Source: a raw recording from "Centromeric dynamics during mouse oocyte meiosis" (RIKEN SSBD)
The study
The collection holds confocal time-lapses of mouse oocytes in meiosis, on SUMO, PIAS ligases, Sgo2 and PP2A at centromeres, and on centromeric cohesion.

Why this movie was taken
It is one of several recordings of oocytes expressing tagged SUMO1, SUMO2 or SUMO3, apparently to compare where they localise. Here it is SUMO2 in its conjugatable (gg) form, going by the folder name; "NG" in the file name may be the fluorescent tag, but this is not stated. No drug treatment is recorded. Left panel: fluorescence, a maximum projection of 10 planes 2.7 µm apart. Green is tagged SUMO2; magenta is unnamed, probably H2B-mCherry (chromosomes). Right panel: transmitted light, middle plane only. Field 30 µm, 0.085 µm per pixel. There are 62 frames about 10 min apart, 0 to 611.2 min; the starting stage is not recorded. 34 frames are missing and black. Jumps of the whole field are probably re-centring on the chromosomes. Images are smoothed, gamma 0.8, with one fixed contrast per channel for this movie, so a weak channel can show mostly background. Bleaching is uncorrected. The projection hides depth.

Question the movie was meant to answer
Where is tagged SUMO2 relative to the chromosomes, and does its distribution or level change over the recording?

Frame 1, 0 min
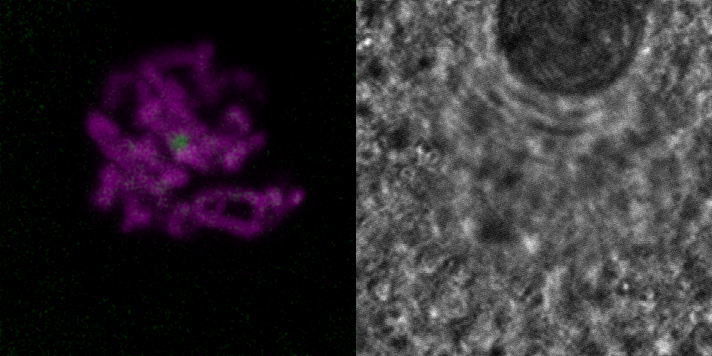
The mouse oocyte is in meiosis I, probably early prometaphase shortly after nuclear envelope breakdown. Its chromosomes are condensed into thick, looped bodies, including one open ring typical of a bivalent held by chiasmata, but they form a broad, disordered cluster with no metaphase plate. Around them the cytoplasm is smoother and poorer in granules, with no clear nuclear boundary, fitting a former nuclear region or an assembling spindle; spindle microtubules are unlabelled.

Normally, the spindle aligns 20 bivalents. Separase then cleaves arm cohesin so homologues part, while Sgo2–PP2A protects centromeric cohesin until meiosis II. SUMO ligases such as PIAS proteins attach SUMO to target proteins, and proteases remove it; SUMO2 can also form chains. The conjugatable tagged SUMO2 can therefore show where modification concentrates, although location alone does not separate free from conjugated SUMO.

At present SUMO2 is chromosome-associated at two levels: one compact focus about 2.5 µm across within the cluster, and weaker patches along many bivalents that clearly exceed the nearly signal-free cytoplasm around them. Fixed mouse oocytes likewise show SUMO-2/3 gathering on chromatin after envelope breakdown (PMC11496499). The focus might be clustered pericentromeric heterochromatin or a remnant of the nucleolus, both known SUMO sites in the mouse oocyte nucleus, which lacks ordinary PML bodies (PMC9194678); without a centromere marker, and in projection, these cannot be distinguished. The smooth dark sphere nearby is probably an oil droplet from microinjection.

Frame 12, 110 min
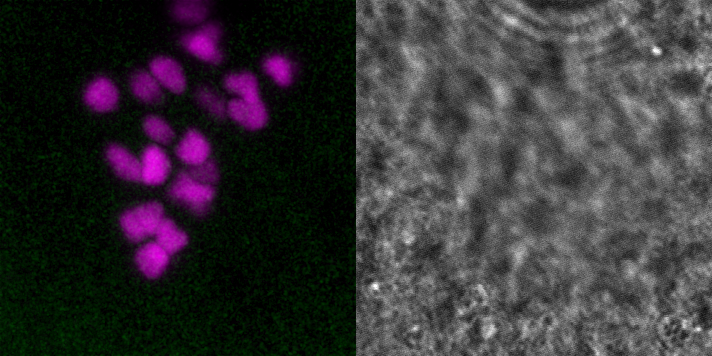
The oocyte has moved through prometaphase I: its bivalents have condensed, separated from one another and begun to arrange themselves, though not at a spindle equator. The open loops shorten into compact bodies within about 20 min; by 60 min these are widely dispersed, and by 110 min they form a narrower, irregular band. In mouse oocytes bivalents first move over the surface of a still-rounded spindle into a prometaphase belt (PMC12457643), and this band may be that stage. Condensin-driven compaction followed by microtubule and motor forces would explain the sequence, though the spindle is unlabelled. The stronger chromosome signal fits compaction, perhaps with continued synthesis of the tagged histone.

SUMO2 leaves the chromosomes and its focus shrinks. The chromosomal patches fade strongly by 20-30 min and are barely above background by 60 min. The focus is about 1.5 µm wide in a gap between chromosomes at 20 min and dimmer and 1 µm wide at 30 min. A speck of 0.8 µm lies off the chromatin at 60 min, so far from the earlier position that it may not be the same body, and none is detectable at 110 min. This favours a dissolving nuclear remnant over clustered centromeres, although it could have left the imaged volume. Diffuse cytoplasmic signal rises slightly, possibly from dispersal or new tagged protein. No SUMO2 enrichment at individual centromeres is visible.

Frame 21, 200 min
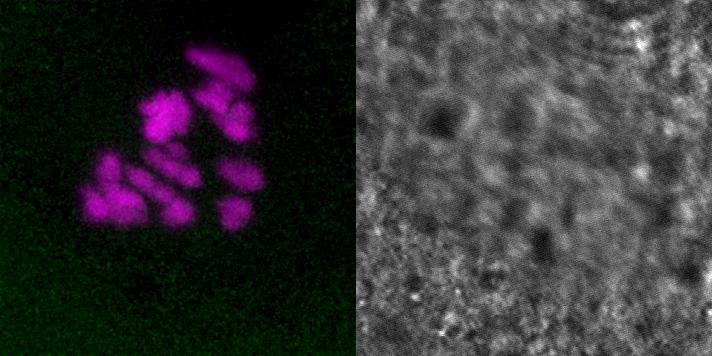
The bivalents are now probably coming under opposing spindle forces, but the oocyte remains in prometaphase I. At 140 min most lie in a curved row around a chromosome-poor space, with three isolated opposite. This resembles the belt of bivalents that forms around the early, rounded spindle in other mouse oocytes (PMC12457643). By 160 min one clear outlier remains, and by 200 min the chromosomes form a more compact group with no plate.

Several bivalents also lengthen along a roughly shared oblique axis, faintly at 160 min and clearly at 200 min. Microtubules pulling homologous kinetochores toward opposite poles, resisted by chiasmata and arm cohesin, would explain this; spindle and kinetochores are unlabelled, and overlap in projection could exaggerate it.

SUMO2 remains diffuse and faint, and its level on the chromosomes matches the surrounding cytoplasm. The signal falls off toward the oil droplet, whose shadow is a likelier cause than a real cytoplasmic gradient. No focus returns and no centromeric enrichment is detectable, so stretching brings no visible SUMO2 recruitment.

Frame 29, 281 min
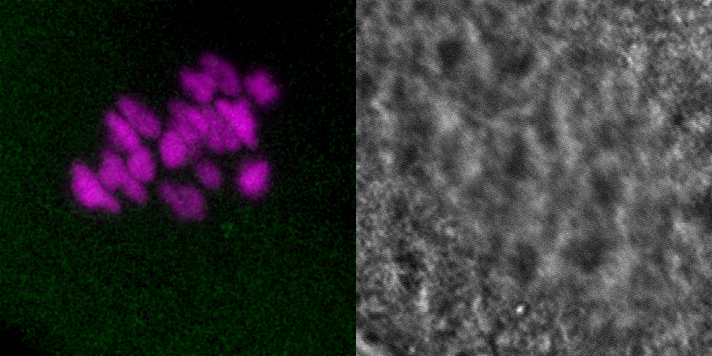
The oocyte is starting to bring its bivalents to a spindle equator, but it has not finished: this is probably late prometaphase I. At 200 min the bivalents were stretched yet scattered. By 230-240 min more of them share one oblique long axis, and by 281 min most lie side by side in a broad band running across that axis. This supports the earlier reading of opposing pulls on homologous kinetochores, with kinesins and microtubule dynamics probably moving bivalents toward the middle. A few still lie off the band on one side, so congression is uneven. No paired sets of homologues move apart, so there is no sign of anaphase or loss of arm cohesion.

SUMO2 stays diffuse in the cytoplasm and no brighter on chromosomes or their ends. A very faint speck off the chromatin at 281 min barely exceeds noise and needs later confirmation. Alignment therefore proceeds without detectable centromeric enrichment of this tagged SUMO2, although weak conjugation could be missed.

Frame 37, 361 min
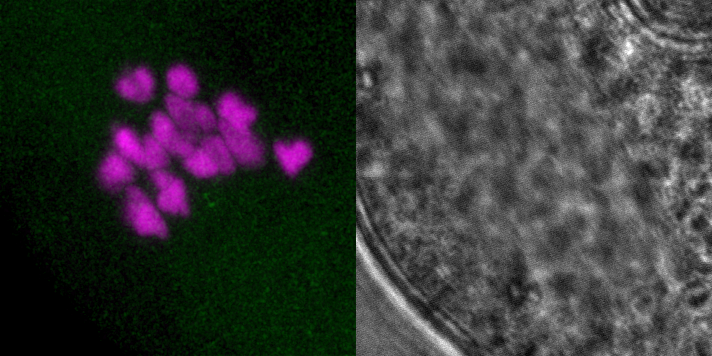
The oocyte is still arranging its bivalents in late prometaphase I, or an untidy metaphase I, and has not formed a flat plate. At 321 min many bivalents are strongly elongated and nearly parallel, the clearest sign so far of opposing pulls. By 351 min they form a crowded, curved group, and at 361 min several look shorter while two rounded bodies sit apart on one side. The group is slightly broader at 361 min than at 281 min, so congression is uneven rather than steadily advancing. Unstable or incorrect kinetochore attachments being released and remade could explain this, but a tilting spindle would also foreshorten bivalents and broaden the group. One compact, triangular bivalent stays beyond the end of the group from 321 min, and no homologue sets separate.

The nearest chromosomes now lie about 6 µm from the oocyte edge, half the distance at 281 min, compatible with early spindle migration, although oocyte rotation could contribute.

SUMO2 stays diffuse, without clear chromosomal enrichment. A faint speck just off the chromatin at 351 and 361 min makes the 281 min speck more credible. It may be a small SUMO2 aggregate or a spindle-pole-associated structure; no pole marker distinguishes them.

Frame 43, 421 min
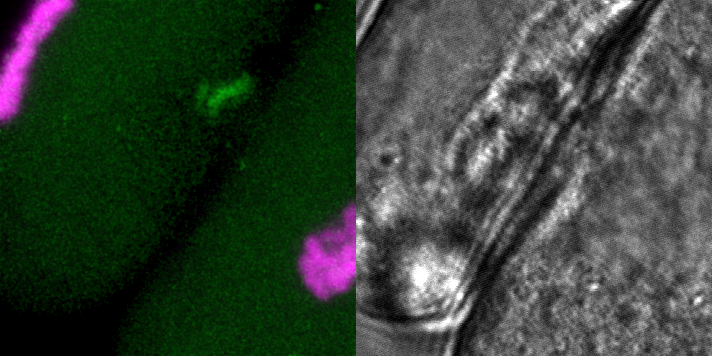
The oocyte has gone through anaphase I and is probably in telophase I, extruding its first polar body. At 391 min a curved band near the cortex holds only about half the chromosome area and signal of 361 min, in smaller rods lying roughly along the direction to the cortex. This could be one already separated homologue set with its sister outside the imaged volume, or a bivalent group only partly imaged. By 421 min two compact chromosome masses lie about 30 µm apart in two cytoplasmic compartments, with membranes between them, and one forms a thin plate against the far cortex of the smaller compartment. APC/C-driven separase activation and arm-cohesin cleavage would explain this; the parting itself, somewhere between 361 and 421 min, was not recorded.

SUMO2 is now redistributed to two places. It concentrates in a short, two-stranded structure between the sets beside the division boundary, where a spindle midzone or forming midbody would be. It is also clearly enriched on the chromosomes, about 1.3 times its surround on the polar-body set and more weakly on the oocyte set, after hours without clear enrichment. Fixed mouse oocytes show SUMO-2/3 on anaphase I chromosomes, but not with Aurora B in the midzone (PMC11496499), so the midzone target here is open. Renewed conjugation as Cdk1 activity falls is one possible cause. Trapped free SUMO2 remains possible in the midzone.

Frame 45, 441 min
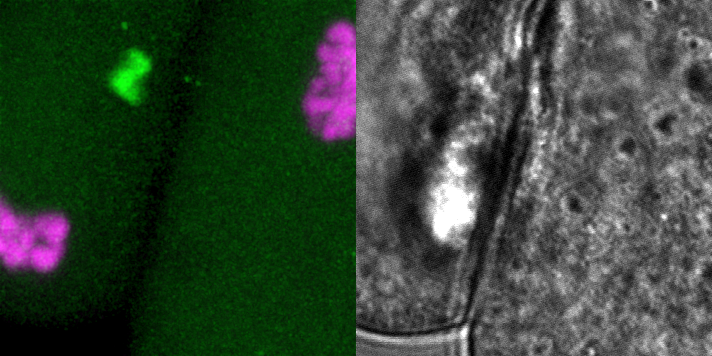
The oocyte is probably finishing telophase I: its midzone is compacting into a midbody while both chromosome sets stay condensed. SUMO2's two thin strands at 421 min merge into a thicker block by 431 min, then a much brighter, slightly bent, two-lobed body about 5 by 3 µm by 441 min, with roughly six times the total signal of 20 min earlier. Cytoplasmic SUMO2 rises only slightly, so this is local build-up rather than a general rise. Continued conjugation, or bundling of already modified midzone proteins, would explain it; trapped free SUMO2 seems less likely but is not excluded.

The SUMO2 body stays about 16-17 µm from each set, and all three turn broadly together as the division boundary swings, fitting one dividing oocyte rather than unrelated neighbours. The body lies on the polar-body side of the boundary. Mouse oocyte midbodies are asymmetric, with a cap that bulges toward the polar body (PMC10654508), so this offset does not argue against a midbody; a tilted furrow seen in projection could add to it.

Both sets look lobed, without decondensation, as expected when meiosis II follows without interphase. SUMO2 remains enriched on them, about 1.5 times its surround on the polar-body set and only weakly on the oocyte's, so telophase chromosomes and midzone hold SUMO2 at the same time.

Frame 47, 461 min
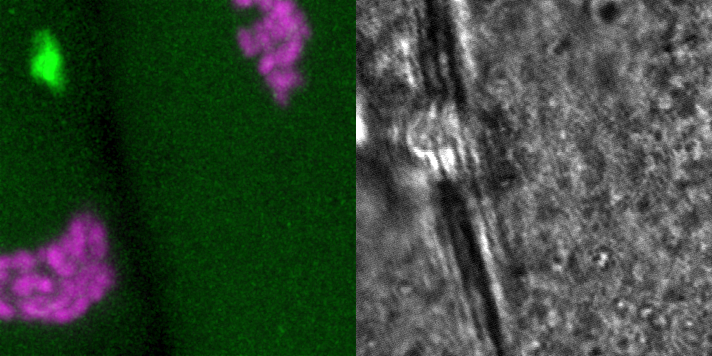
The oocyte is probably completing polar-body extrusion as its chromosomes rearrange for meiosis II. SUMO2's two-lobed body has drawn into one bright, tapered body, as expected if midzone microtubules and their SUMO-modified proteins keep bundling. Its total signal is no lower than at 441 min and bulk cytoplasmic SUMO2 changes little, so the material stays concentrated rather than dispersing.

Both chromosome sets remain condensed but look less like smooth masses: one forms a curved band of distinct looped bodies, the other a ragged, tapering group. Chromatid pairs separating from the telophase clump before a second spindle forms would explain this, though rotation and cropping at the field edge contribute. As the clumps loosen, SUMO2 on the polar-body set falls to little more than its surround and it stays weak on the oocyte's set, so the telophase chromosomal enrichment is transient while the midzone material persists.

The polar-body set now lies much nearer the boundary, so the angle between the two sets seen from the SUMO2 body has narrowed and the three structures are no longer turning as a rigid unit. The SUMO2 body still sits about 4 µm to the polar-body side, compatible with an asymmetric midbody in a furrow that is oblique to the view.

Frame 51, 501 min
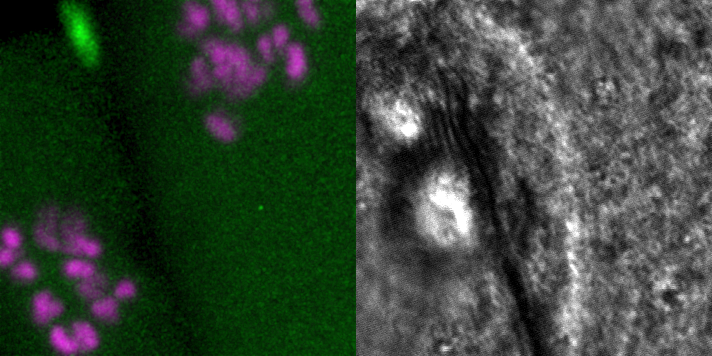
The oocyte is probably entering prometaphase II, since both chromosome sets have come apart into separate condensed bodies. By 481 min the set in the polar body opens into a broken ring of distinct rods; by 501 min both sets are loose groups of short bodies with no plate. The chromosomes never visibly decondense, as expected when Cdk1 activity rises again without interphase. Dispersal probably reflects loss of telophase clumping and capture by newly assembling microtubules, which are unlabelled. The near-synchrony fits products of one division, with polar-body chromosomes still responding to similar cytoplasm.

SUMO2's tapered body becomes a slimmer rod: it keeps a length of about 5 µm but narrows from 2.8 to 1.9 µm, and its total signal falls by about half between 461 and 501 min. It now lies closer to the division boundary, its outer end flanked by signal-free space, possibly at the narrowing neck between the two cells. This makes a midbody more plausible, although no connection across the boundary is visible. Compaction with loss of some midzone proteins could explain the thinning, and a change of depth could add to the dimming. SUMO2 on the chromosomes meanwhile fades to nearly the cytoplasmic level, so the telophase enrichment is lost as meiosis II begins.

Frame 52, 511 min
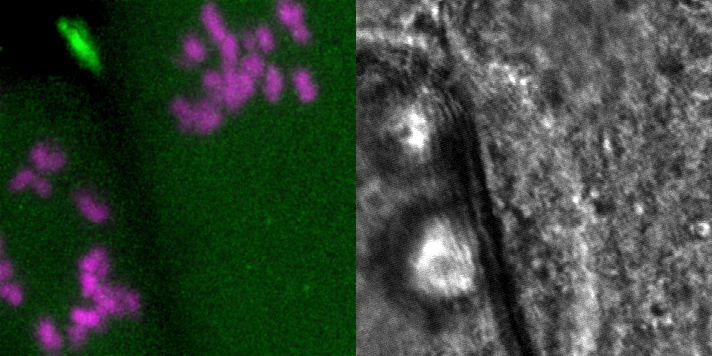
The oocyte appears to be in prometaphase II, with its polar body nearly sealed off. The SUMO2 rod now lies in signal-free space just beyond the polar body's rounded edge, its inner end pointing into the cleft between the two cells. A midbody in a very thin neck, or a remnant already cut free, fits this place; in other mouse oocytes the midbody remnant also ends up in a distinct space between egg and polar body (PMC10654508). No bridge is resolved, so abscission cannot be judged. SUMO2 stays concentrated there, so modified midzone proteins are probably held in a dense, slowly exchanging structure.

The chromosomes keep rearranging. Those in the polar body spread into separated clusters around an open centre, while the oocyte's set becomes a tighter core with short rods projecting outward. Several bodies look two-lobed, as sister chromatids joined at protected centromeres would, although overlap could mimic this. Microtubule capture probably drives the movement, but neither set forms a plate, and SUMO2 on both is now barely above the surrounding cytoplasm.

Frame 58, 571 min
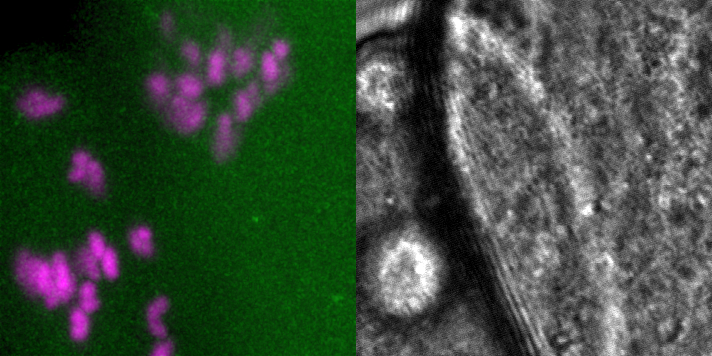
The oocyte is still in prometaphase II: its chromosomes keep loosening and rearranging without forming a plate. Its tight core had opened into a rounded group of separate bodies by 521 min. By 571 min these lie farther apart, several with similar long axes. Microtubule attachment and pulling would explain this, but sister kinetochores and spindle are unlabelled. The polar body's chromosomes, still condensed, go from a rough arc to one dense clump with scattered outliers, so they too appear mobile but unaligned.

SUMO2's rod is intact and bright at 521 min but absent at 571 min. Midbody disassembly, or release after abscission, could explain this. However, the two cells have shifted and the signal-free cleft has mostly left the field, so the rod may simply lie outside the imaged volume. Diffuse SUMO2 is somewhat brighter in the oocyte, perhaps from new synthesis or a changed depth; a link to the rod's loss is unproven. Neither chromosome set gains detectable SUMO2.

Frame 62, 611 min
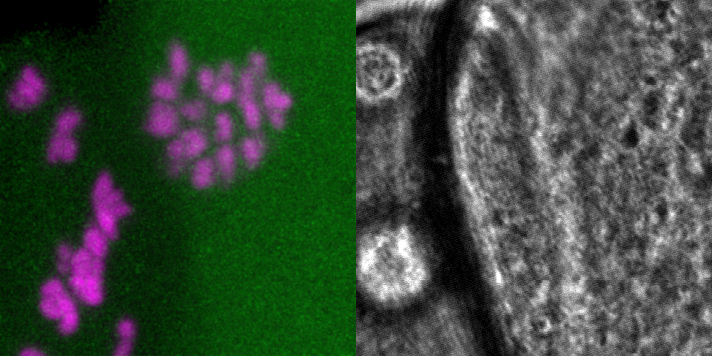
The oocyte has gathered its chromosomes into a more orderly group, probably in late prometaphase II, but no edge-on metaphase plate is visible. At 591 min the loose bodies draw closer, many with parallel long axes, as opposing pulls on sister kinetochores would produce. By 611 min at least 16 resolvable bodies, where 20 are expected, fill a rounded area roughly 12 µm wide. A plate seen face-on could also look like this, and projection cannot exclude it. No sisters separate, fitting intact centromeric cohesion.

The polar body's condensed chromosomes regroup into an irregular row with outliers. Those outliers disappear and return, so some probably cross the edge of the imaged volume.

SUMO2's rod does not return. Diffuse SUMO2 becomes brighter in the oocyte, to about twice the polar-body level, while the polar body's stays flat or falls slightly. New synthesis with little exchange between the cells could explain this, as could changed depth. Across the recording, SUMO2 concentrates in an early focus with weaker patches on prometaphase chromosomes, then in the midzone or midbody and transiently on the telophase chromosomes. It shows no detectable centromeric enrichment, and chromosomes now match their surroundings.

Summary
This mouse oocyte appears to go from early prometaphase I, through first polar body extrusion, into prometaphase II. Condensed bivalents start as a disordered cluster with one SUMO2 focus and weaker SUMO2 patches on the chromosomes (0 min), both gone by 110 min as they compact. From 200 to 361 min many bivalents elongate along similar axes, as expected when opposing microtubule pulls are resisted by chiasmata and arm cohesin. They never form a tidy plate in the frames available.

Separase presumably then cleaves arm cohesin. The separation falls between 361 and 421 min: at 391 min only half the chromosome signal is in view, possibly one separated set, and by 421 min two compact sets lie in adjoining compartments. SUMO2 gathers between them and on the chromosomes themselves. The body between them brightens until 441-461 min, then narrows into a rod (501-521 min), probably midzone becoming midbody, while the chromosomal signal fades by about 500 min. The chromosomes never visibly decondense, fitting direct entry into meiosis II. Both sets disperse by 501 min. By 611 min the oocyte's set forms a rounded group, in late prometaphase II or a face-on plate, with no visible sister separation. Spindle, kinetochores and cohesin are unlabelled, so these mechanisms are inferred.

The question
The movie answers this partly. Tagged SUMO2 changes place: one focus and chromosomal patches (0 min); diffuse cytoplasmic signal without clear chromosomal enrichment (110-361 min, for example 281 min; at most slight at 391 min); then a bright body between the separated sets (421-521 min, strongest at 441-461 min), absent at 571-611 min, together with a transient enrichment on the telophase chromosomes (421-441 min, up to about 1.5 times the surround on the polar-body set). The same early focus, late body and telophase chromosome signal appear in sibling SUMO2 recordings. Diffuse signal rises over the recording in the oocyte and by 611 min is about twice that in the polar body.

No centromeric enrichment is detectable, but without a centromere marker, and with projection, weak signal and one contrast setting, low-level conjugation could be missed. Free and conjugated SUMO2 are indistinguishable. Missing frames, shifting depth and uncorrected bleaching limit timing and level comparisons.

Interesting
1. SUMO2 accumulates between the separating sets while its cytoplasmic level changes little, and at the same time on the telophase chromosomes. This suggests modified midzone and chromosomal proteins. Fixed mouse oocytes showed SUMO-2/3 on anaphase I chromosomes but not with Aurora B at the midzone (PMC11496499), so the midzone target is unknown. I am confident of both concentrations and fairly confident of midbody identity: oocyte midbodies have a cap bulging toward the polar body and leave a remnant between the two cells (PMC10654508). Co-imaging tubulin and a midbody marker, comparing non-conjugatable SUMO2 and inhibiting SUMO conjugation would test this.

2. The early focus shrinks and disappears as prometaphase proceeds (20-110 min). It could be a dissolving remnant of the nucleolus; clustered pericentromeric heterochromatin is less likely because it lay off chromatin. An ordinary PML body is unlikely, since mouse oocytes lack them (PMC9194678). Confidence is low to moderate. Nucleolar and centromere markers, imaged from before nuclear envelope breakdown, could identify it.

3. The polar body's chromosomes stay condensed and disperse alongside the oocyte's (481-611 min). They may still experience Cdk1 activity and microtubule forces. I am confident of the condensation and rearrangement, but not of the cause. A Cdk1 activity reporter, labelled tubulin and brief nocodazole treatment would test it; photobleaching could show whether the two cells still exchange cytoplasm.

